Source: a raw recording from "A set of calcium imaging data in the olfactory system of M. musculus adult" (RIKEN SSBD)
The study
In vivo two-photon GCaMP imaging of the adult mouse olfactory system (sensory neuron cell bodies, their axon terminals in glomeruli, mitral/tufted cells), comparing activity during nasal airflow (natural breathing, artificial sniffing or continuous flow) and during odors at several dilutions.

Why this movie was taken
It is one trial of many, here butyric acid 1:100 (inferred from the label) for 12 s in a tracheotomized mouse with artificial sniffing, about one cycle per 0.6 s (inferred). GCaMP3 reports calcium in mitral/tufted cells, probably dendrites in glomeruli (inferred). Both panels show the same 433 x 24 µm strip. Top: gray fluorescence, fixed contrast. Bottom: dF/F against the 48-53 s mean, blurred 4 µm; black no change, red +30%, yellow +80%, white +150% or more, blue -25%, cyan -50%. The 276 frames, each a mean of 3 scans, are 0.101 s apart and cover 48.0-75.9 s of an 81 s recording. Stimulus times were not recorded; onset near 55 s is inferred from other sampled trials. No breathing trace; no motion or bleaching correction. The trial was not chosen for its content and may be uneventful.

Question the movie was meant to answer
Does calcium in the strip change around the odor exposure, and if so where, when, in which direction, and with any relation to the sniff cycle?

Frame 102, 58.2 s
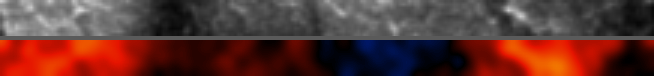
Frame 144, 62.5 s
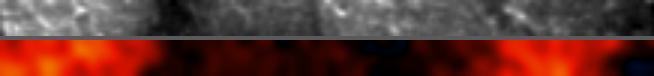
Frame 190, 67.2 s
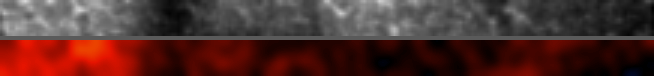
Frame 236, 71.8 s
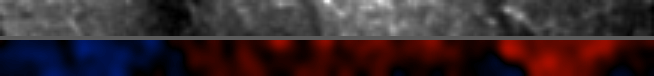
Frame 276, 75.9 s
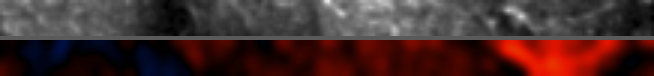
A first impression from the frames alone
Airflow-timed pulses regrow after silence to several times their usual pre-odor size. Seen: pulses are mostly 3-5% before odor (at most about 10%), nearly absent at 67.8-68.6 s, then grow to about 25%, with the same V-shaped territory active at 71.0, 73.5 and 75.9 s. Residual odor should shrink, not grow. The notes report that all four trials repeat this. Inference: external tufted cells are known to burst intrinsically and entrain to sniffing, so a rebound in excitability or loss of tonic inhibition could amplify ordinary airflow input; altered airflow is also possible.

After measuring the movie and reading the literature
Sniff-timed glomerulus activity returns stronger after odor ends
In 4 of 4 trials of one imaged field, a patch of the mouse olfactory bulb dipped after a 12-second butyric acid exposure and then settled at higher calcium with sniff-timed pulses 1.4 to 2 times larger than before the odor; the cause is untested and leftover odor is not excluded.

The tests that would settle the cause (blank air, odor measurement, sensory-axon imaging, axial motion) could not be run, and the one test I could run, pulse timing, did not decide it.

In this strip of mouse olfactory bulb, calcium in mitral/tufted cells (inferred) rises and falls once per 0.60 s in every region before odor. Butyric acid then drives two regions hard: the left glomerulus, which keeps pulsing strongly, and a dim V-shaped patch on the right, which responds first in 2 of 4 trials, ties in 2, and adapts from about 80% to 25-38%.

After odor the two part ways. The left glomerulus stays at or below baseline with ordinary pulses. The right patch dips, with its lowest peak near 67.9 s in 3 of 4 trials, then climbs over four to five sniffs to a plateau from about 71 s to the end. In 4 of 4 trials all 7 late cycles exceed the largest of 11 pre-odor cycles in peak and amplitude. All trials share one field and probably one animal.

The first reader's size needs correction. Peaks rise from about 3-4% to 24-27%, but mean level rises 17-19%, while the pulse itself grows 1.4-fold in the main movie and 1.9-2.0-fold in the others. In the main movie pulse amplitude recovers by 68.5 s and the rest is a rising level.

The larger pulses are local to about x 520-600. The level rise is less so: the middle areas gain 3.5-7%. Fine image pattern also changes slightly, in the patch and the middle glomerulus alike, so small motion is present but does not explain a local doubling.

Relative to the middle glomerulus, the patch lags 35-54 ms before odor, leads 96-106 ms late in odor, and leads 9-25 ms after it has regrown. The added component leads by about 37 deg, between airflow timing and odor-added timing and slightly nearer to odor. I favor remaining odor acting on a recovering, sensitive glomerulus (about 45%). The first reader's argument that residual odor must shrink is not safe, since adaptation can lift faster than odor clears. Rebound excitability (about 30%) is the main rival, favored modestly by the lack of decline. Both are inferred.

The record has no paper text; the probable source, Iwata 2017, was unavailable and may plot these trials. The nearest paper opened reports transient OFF responses in glomerular-layer cells (PMC3578271); the odor afterimage paper (PMC3761593) could not be opened. What remains new is the dip followed by larger, earlier sniff-locked pulses in one patch.

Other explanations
1. Rebound excitability or loss of inhibition amplifying airflow input (first reader's idea), about 30%. For: suppression comes first, regrowth takes 4-5 cycles, rhythm follows the sniff clock, no decline by 76 s. Against: pulses shift earlier by about 26-47 deg (about 43-79 ms), so it is not a simple scaling; the pulses of the left area and x 200-300 do not rebound. External tufted cells are not identifiable.
2. Odor afterimage or persistent activity without odor, about 15%. For: same territory, height near late odor. Against: the dip and the timing different from odor.
3. Altered airflow after valve switching, about 6%. Against: period and pulse amplitude of the middle glomerulus and x 200-300 unchanged. For: their mean level also rises 3.5-7%, so a small global component exists; a flow change felt by one glomerulus is not excluded.
4. Motion or focus, about 3%. For: fine-pattern correlation falls from 0.985-0.994 (pre-pre) to 0.90-0.95 (pre-post) in both the patch and the middle glomerulus, and the sniff-locked lateral shift estimate rises from about 0.2 to 0.3-0.5 px, so the image changes slightly. Against: the middle changes as much without larger pulses; the patch is diffuse. Axial motion cannot be tested in one plane.
5. Slow spontaneous fluctuation, about 1%: similar timing in 4 of 4 trials.

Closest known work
Nearest opened: PMC3578271 (juxtaglomerular neurons; passages). Same: calcium increase after odor offset in the glomerular layer; OFF responses in 3% of responding cells, 2% of glomerular regions. Differs: a separate response type (3% OFF against 85% ON), described as transient, whereas here an odor-excited patch dips, then regrows sniff-locked to a plateau of at least 5 s.
PMC6397952 (passages): mitral/tufted cells responding to concentration decrements within a sniff; spikes.
PMC4254087 (passages): prolonged mitral cell bursts linked to odor afterimages; single rat cells.
PMC5951802 (passages): glomerular habituation until odor offset, as here; no regrowth in passages read.
PMC7378796 (passages): sniff-locked calcium in sensory and output neurons; no post-odor enhancement in passages read.
PMC4672005 (passages): mitral/tufted responses with concentration and adaptation; no post-odor regrowth in passages read.
Not opened: PMC3761593 (Patterson 2013, odor afterimage; tried, not in the open collection), the most relevant by title; PMC4585128 and PMC8474650 (adaptation; abstracts only).
Left as new: the dip followed by larger, earlier sniff-locked pulses in one glomerular patch.

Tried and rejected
Global airflow or sniff-rate change as sole cause: rejected by unchanged period and pulse amplitude elsewhere. Lateral drift as main cause: rejected. Carry-over building up across trials: pre-odor peaks do not grow from trial 21 to 25 (4.0, 3.6, 2.8, 3.0%); intervals unknown. Timing as a decisive test of airflow against odor drive: inconclusive, both raw and for the added component.
Processing: each frame averages 3 scans (about 6 samples per sniff), which blunts peaks equally in all periods and cannot raise one patch. The 4 um blur cannot create a patch over 50 um wide. The 48-53 s baseline sets the zero level but not peak-to-trough size. The excerpt hides what precedes 48 s and follows 76 s, so duration and decline are unknown. The gray panel agrees, though its clipped black level exaggerates percentages in dim tissue; those were not used. The unsubtracted detector offset in the color panel understates percentages but not ratios within the patch.

